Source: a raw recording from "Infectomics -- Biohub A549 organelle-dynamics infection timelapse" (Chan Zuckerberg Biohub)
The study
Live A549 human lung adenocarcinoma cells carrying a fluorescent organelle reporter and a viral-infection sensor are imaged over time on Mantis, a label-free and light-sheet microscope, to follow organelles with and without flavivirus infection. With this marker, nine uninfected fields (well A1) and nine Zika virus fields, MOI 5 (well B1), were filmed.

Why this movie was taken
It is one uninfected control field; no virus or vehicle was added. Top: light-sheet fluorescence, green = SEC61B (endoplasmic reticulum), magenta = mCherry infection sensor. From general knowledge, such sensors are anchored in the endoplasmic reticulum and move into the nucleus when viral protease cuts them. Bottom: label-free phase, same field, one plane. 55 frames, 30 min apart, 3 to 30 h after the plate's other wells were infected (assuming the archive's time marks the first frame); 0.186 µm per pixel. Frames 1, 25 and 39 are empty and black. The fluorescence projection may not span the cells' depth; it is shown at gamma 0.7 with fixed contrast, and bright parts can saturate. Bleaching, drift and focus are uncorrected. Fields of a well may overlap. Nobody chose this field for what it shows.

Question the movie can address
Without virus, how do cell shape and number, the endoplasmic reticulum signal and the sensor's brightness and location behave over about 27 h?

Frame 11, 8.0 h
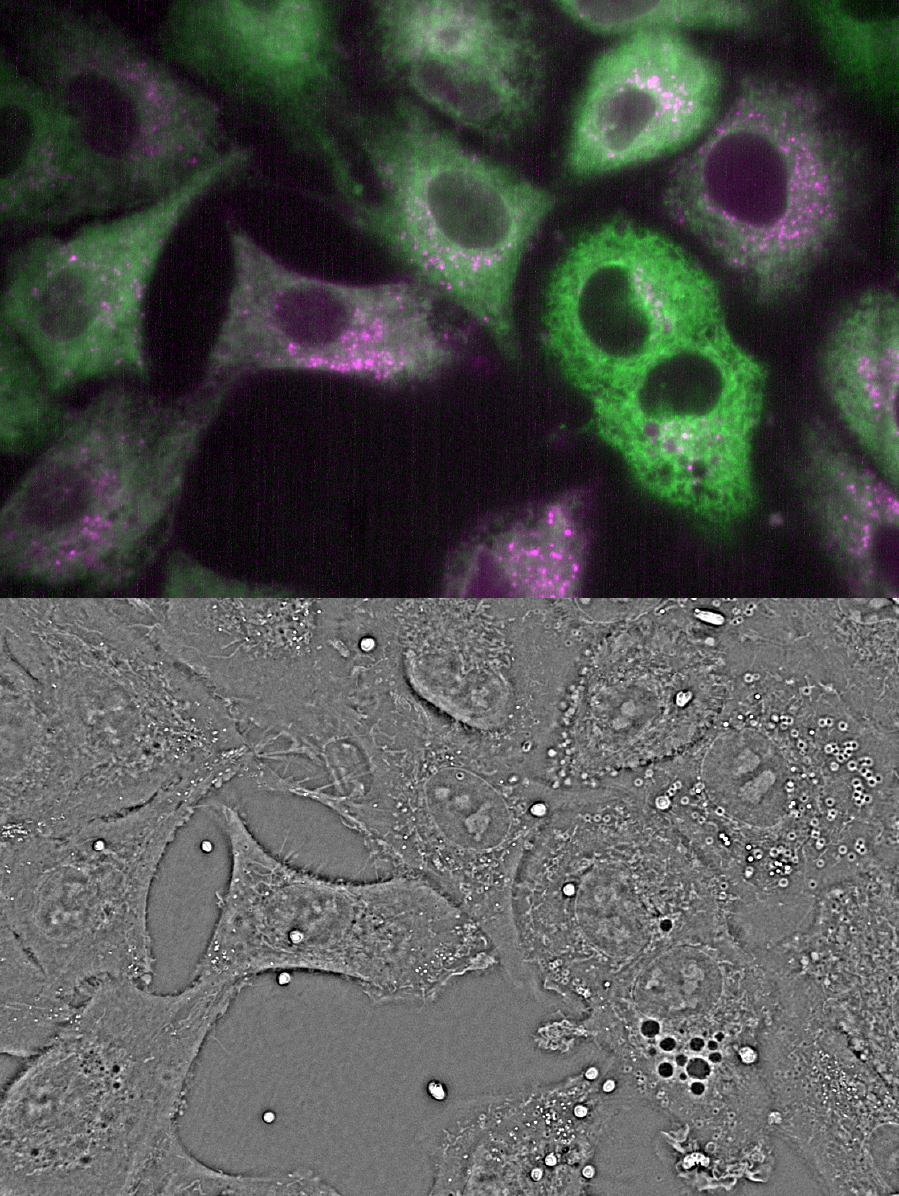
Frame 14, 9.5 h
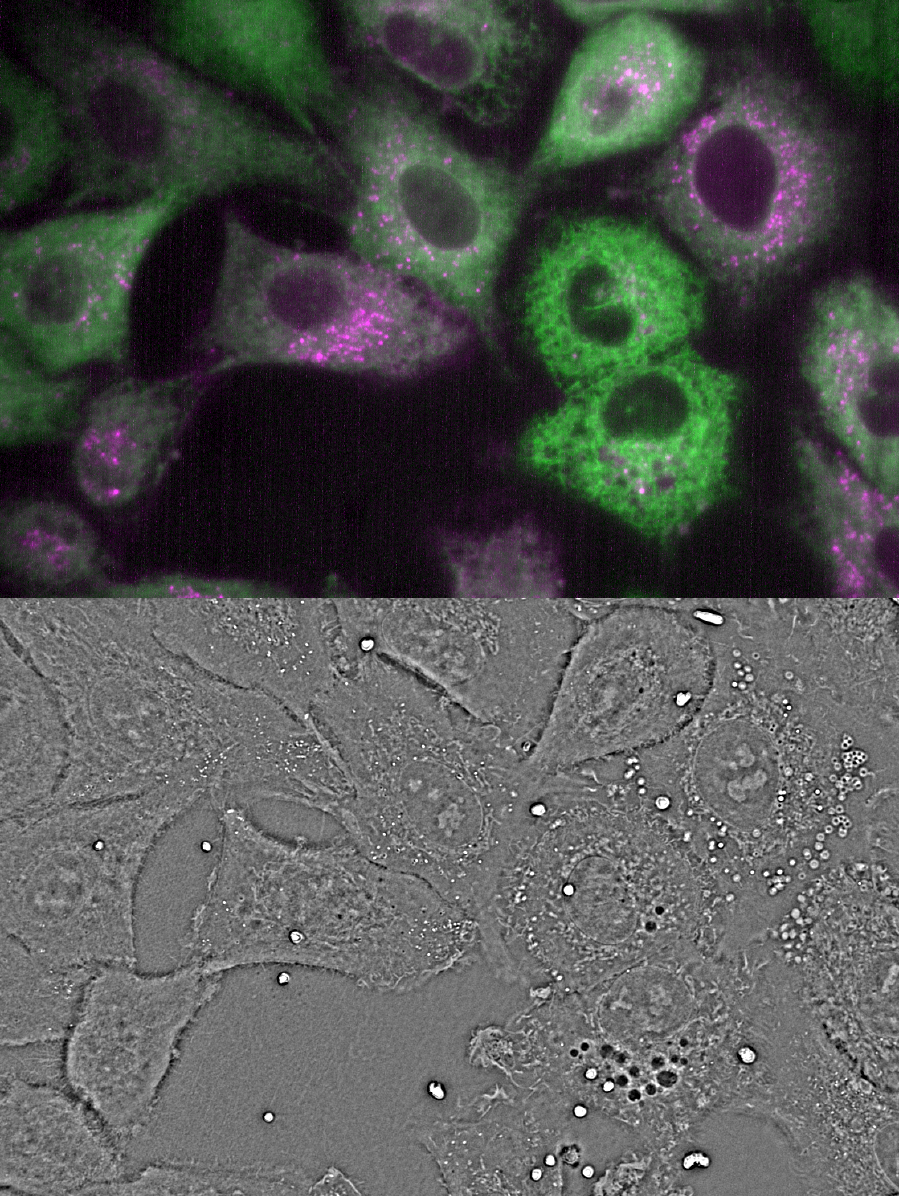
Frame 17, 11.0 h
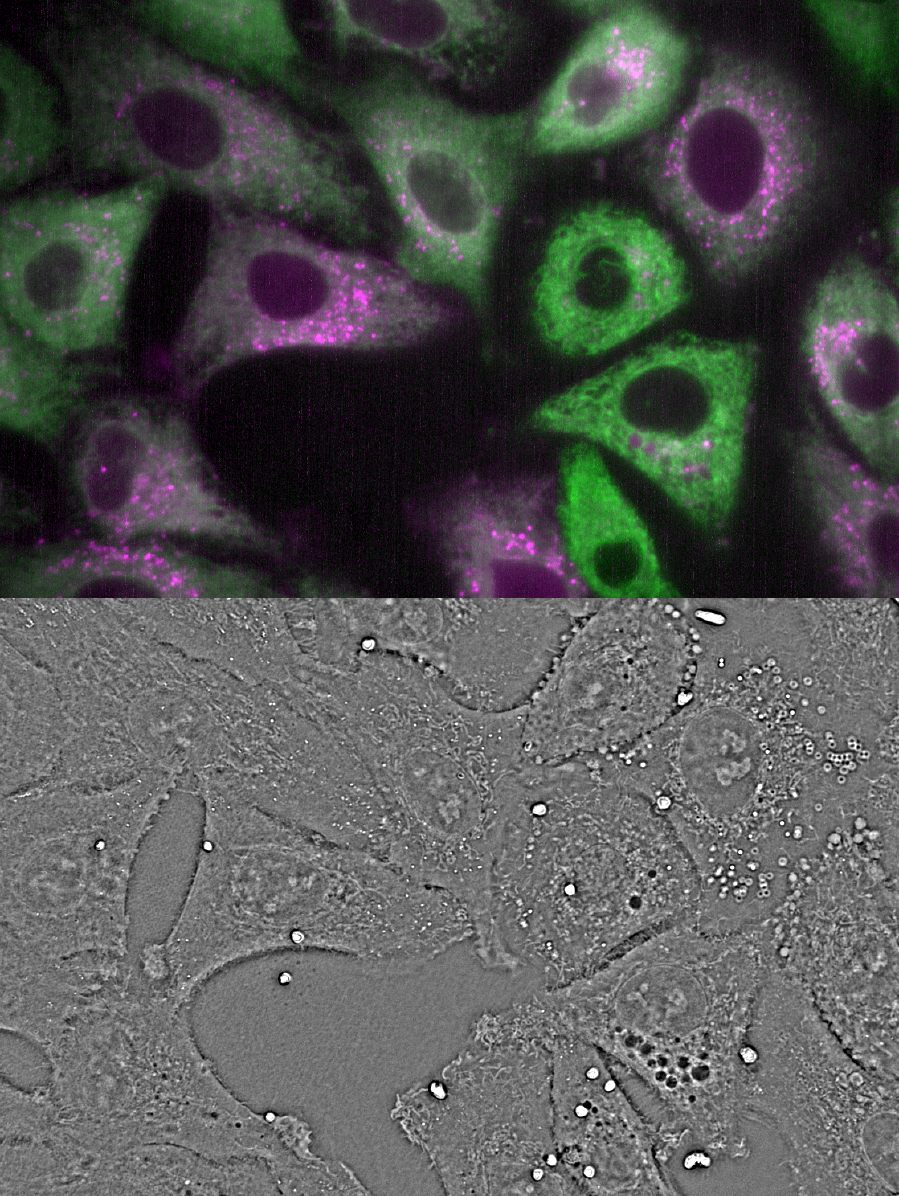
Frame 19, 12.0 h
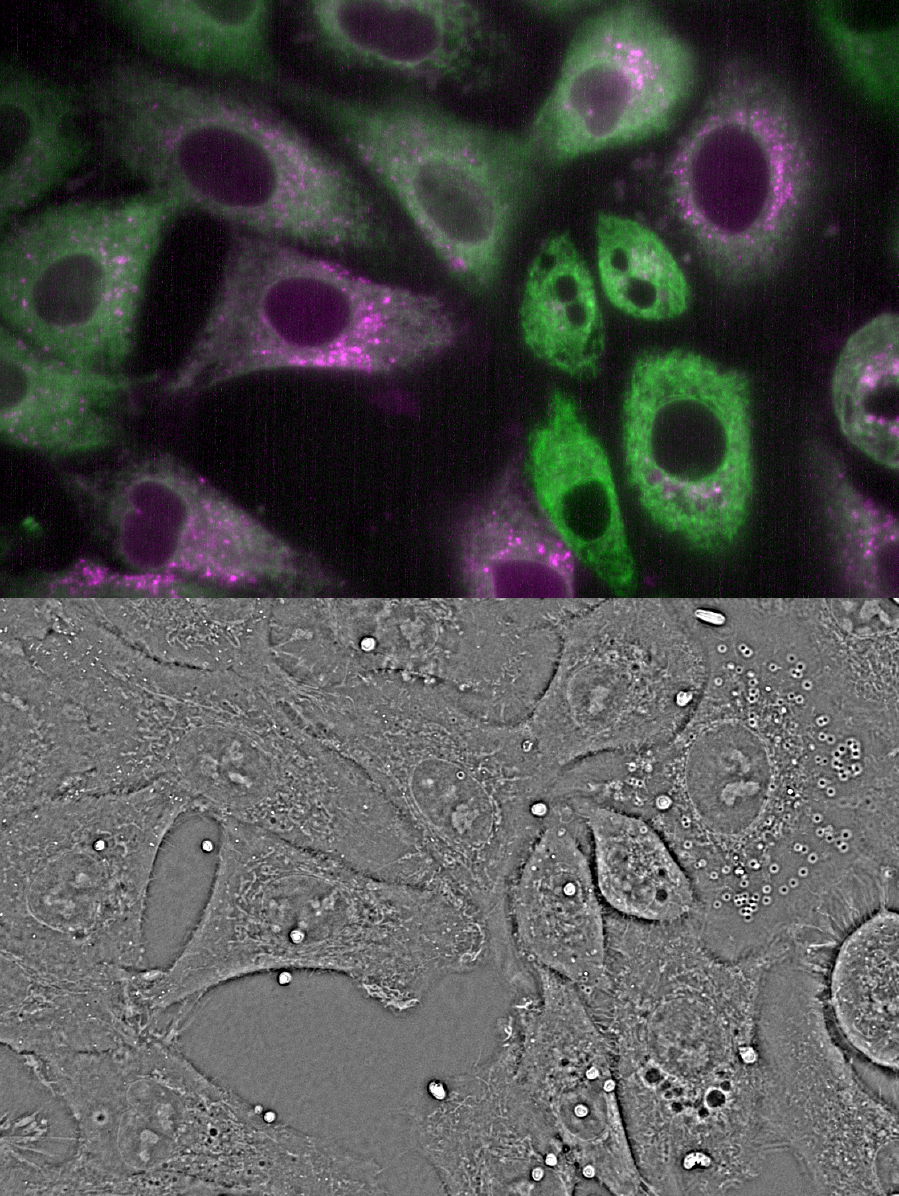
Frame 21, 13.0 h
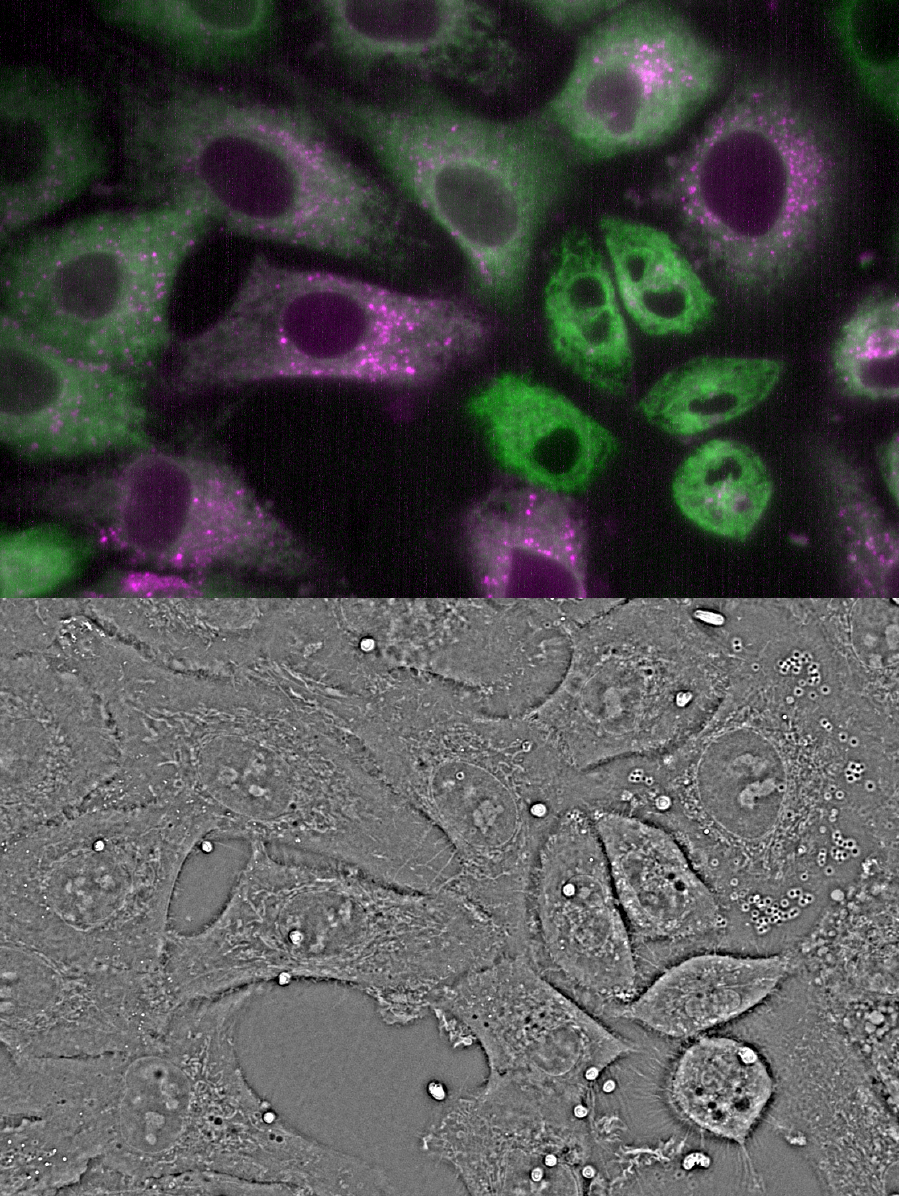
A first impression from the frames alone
An ER strand across the nucleus precedes bilobed daughter nuclei and apparent re-fusion of the daughters. Seen: an ER strand crosses the nucleus at 9.5-11.0 h and the nuclear outline is already indented before that. The cell rounds at 11.5 h. Both daughters show two ER-free lobes at 12.0-13.0 h. The cleft is gone in ER and phase by 14.0 h, and one undivided cell with two nuclei remains to 30.0 h. Known: chromatin in the cleavage plane or a persistent bridge can cause late furrow regression and binucleation. Inference: a deep nuclear fold, or the defect behind it, may carry through mitosis and predispose the cell to fail. Lobing in both daughters points to a mother-cell or spindle defect more than a local accident. The case is single, and an edge cell with a similar strand probably divided normally.

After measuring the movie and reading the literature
Two new daughter cells appear to merge again
In an uninfected lung cancer cell culture, one cell with a creased nucleus divided into two daughters with lobed nuclei that, about two hours later, looked like a single cell with two nuclei; other divisions filmed in the same well show that neither the crease nor the lobed nuclei is enough to predict this.

No marker here shows membrane, midbody or DNA, and the boundary tests that could be run cannot tell one cell from two tightly pressed cells. With that limit, the sequence the first reader described is in the pixels. One of two bright neighbouring cells, probably sisters, has a kidney-shaped nucleus, and in frames 14-17 a thin SEC61B line runs across it. The line stands out against the nucleoplasm (97th percentile/median up to 2.89, against 1.5-1.7 earlier) and is absent from the neighbouring nucleus. Focus shifts, so its onset cannot be dated. The cell rounds at 11.5 h, and at 12.0 h two daughters lie side by side, each with at least two ER-free lobes. Because each nucleus is a single bean shape later, these may be sections through one bent nucleus.

The cleft is unmistakable for four frames, then goes. Phase along it jumps from 29 to 97 grey levels, the background value, between frames 22 and 23. The ER closes from the lower end, starting a frame earlier. For 16 h there is one outline around two nuclei, each the size of a normal daughter nucleus.

The best reading is late furrow regression after failed abscission, about 80%, in 1 of about 33 at least partly visible divisions in five fields of one well. For it are the missing phase line, by eye, where neighbours keep one, and no re-separation. Against it, the ER brightness of the two halves equalises at closure but later diverges again, and a projection that may not span the cell could hide an oblique boundary.

The causal idea is not supported. Of two recognised long-lasting strands before mitosis, one preceded regression; the other, in field 000000, preceded daughters that separated. Shorter-lived strands just before rounding precede ordinary divisions. At least six other divisions gave a lobed daughter nucleus without visible re-merging. These counts are small and by eye, so they cannot give a rate or rule a weak effect out. Cause is untested.

No paper accompanies the data. Cytokinesis failure without drug is known in cancer cells (PMC5438690). The nearest paper, PMC7773337, links retained membrane-chromatin contacts to misshapen nuclei and binucleation. Only the single-cell order of events is left as new. Two-nucleus cells exist in this uninfected well from the first frames of field 002001, so such cells in infected wells need not be viral. A DNA and membrane marker would settle fate and trigger.

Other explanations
1. The daughters stayed separate but pressed together or overlapped: about 16%. For: known abutting cells score the same; ER brightness of the sides differs again later. Against: common outline, no phase line by eye, no re-separation in 16 h. 
2. Fusion of two fully separated daughters: about 4%. For: dark phase gap at frames 20-22. Against: an intercellular bridge usually persists this long (established knowledge), so regression is simpler. 
Causes, a separate question from fate and mostly untestable here: 
3. The fold, or an envelope-chromatin tether, contributed: about 5%. For: order of events; forced membrane-chromatin attachment gives misshapen nuclei and binucleation (PMC7773337). Against: n = 1, a strand-bearing counter-example and common lobing without failure. 
4. Segregation or spindle defect, or chromatin in the furrow, unrelated to the fold: plausible, not testable. For: both daughters lobed, irregular plate at frame 18. Against: nearly equal nuclear sections, no visible bridge. 
5. The strand is ordinary envelope folding before division. For: intranuclear ER strands in the last frame(s) before rounding in field 000000 (frame 15) and field 002001 (frames 5, 21), each followed by division. Against: frames 14-15 are 1.5-2 h before rounding, early for prophase. 
6. The lobes are sections through a bent or ring-shaped early nucleus, which need not be abnormal. For: each nucleus is one bean shape later. Against: lobing is milder or absent in the neighbour's daughters.

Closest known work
Nearest: PMC7773337 (passages opened): in HeLa, persistent membrane-chromatin attachment through LAP1/Torsin imbalance gives aberrant post-mitotic nuclei, DNA bridges, lagging chromosomes and binucleated cells. Same: misshapen nuclei plus binucleation. Differs: induced by overexpression; no pre-mitotic fold followed to the outcome. 
PMC5438690 (passages opened): cytokinesis failure and binucleate cells in HeLa, HEK293 and TSA/pc spheroids by time-lapse, with binucleate cells also in 2D. Same: failure without drug. Differs: 3D; no ER or nuclear fold. 
PMC9066052 (passages opened): live GFP-Sec61beta in mitotic RPE-1, ER-ensheathed misaligned chromosomes; cytokinesis failure counted among other fates. Differs: not interphase folds. 
PMC9243388 (passages opened): review of nuclear folds and nucleoplasmic reticulum. The passages read give no link to failed division. 
PMC13672370 (passages opened): cytokinesis failure gives binucleated tetraploids, without the nuclear deformation seen after mitotic slippage. Differs: induced, RPE-1. 
PMC5192180, PMC8699595, PMC12217976 (search abstracts only): chromatin in the furrow, the abscission checkpoint, binucleation or abandoned cytokinesis. 
Left as new: only the single-cell order fold, lobed daughters, apparent regression in one A549 cell, with no shown link between the steps.

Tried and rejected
ER valley as septum detector: fails its positive control, since known separate abutting cells score like a single cell. Phase minimum path: detects the open cleft (17-29 against about 97) but not tight contact, and mostly misses the boundary of control sister pairs. ER left/right ratio: falls as the cleft closes, then 0.82-1.29. Section area: no difference between the mother nucleus and its neighbour. 
Projection and excerpting: the projection may not span the cell's depth, so it could hide an oblique septum or overlap, make one bent nucleus look like separate lobes, and hide or reveal strands with focus. It could not easily create the open cleft, which is also in the single-plane phase. No averaging was applied to the frames; light Gaussian smoothing only in measurements. Frame 34 is out of focus and frames 1, 25, 39 are empty; none falls in frames 14-24. 
Not run: a strand-versus-outcome rate (focus hides strands; only two long-lasting ones recognised), blinded scoring, infected fields, any DNA, membrane or midbody readout.

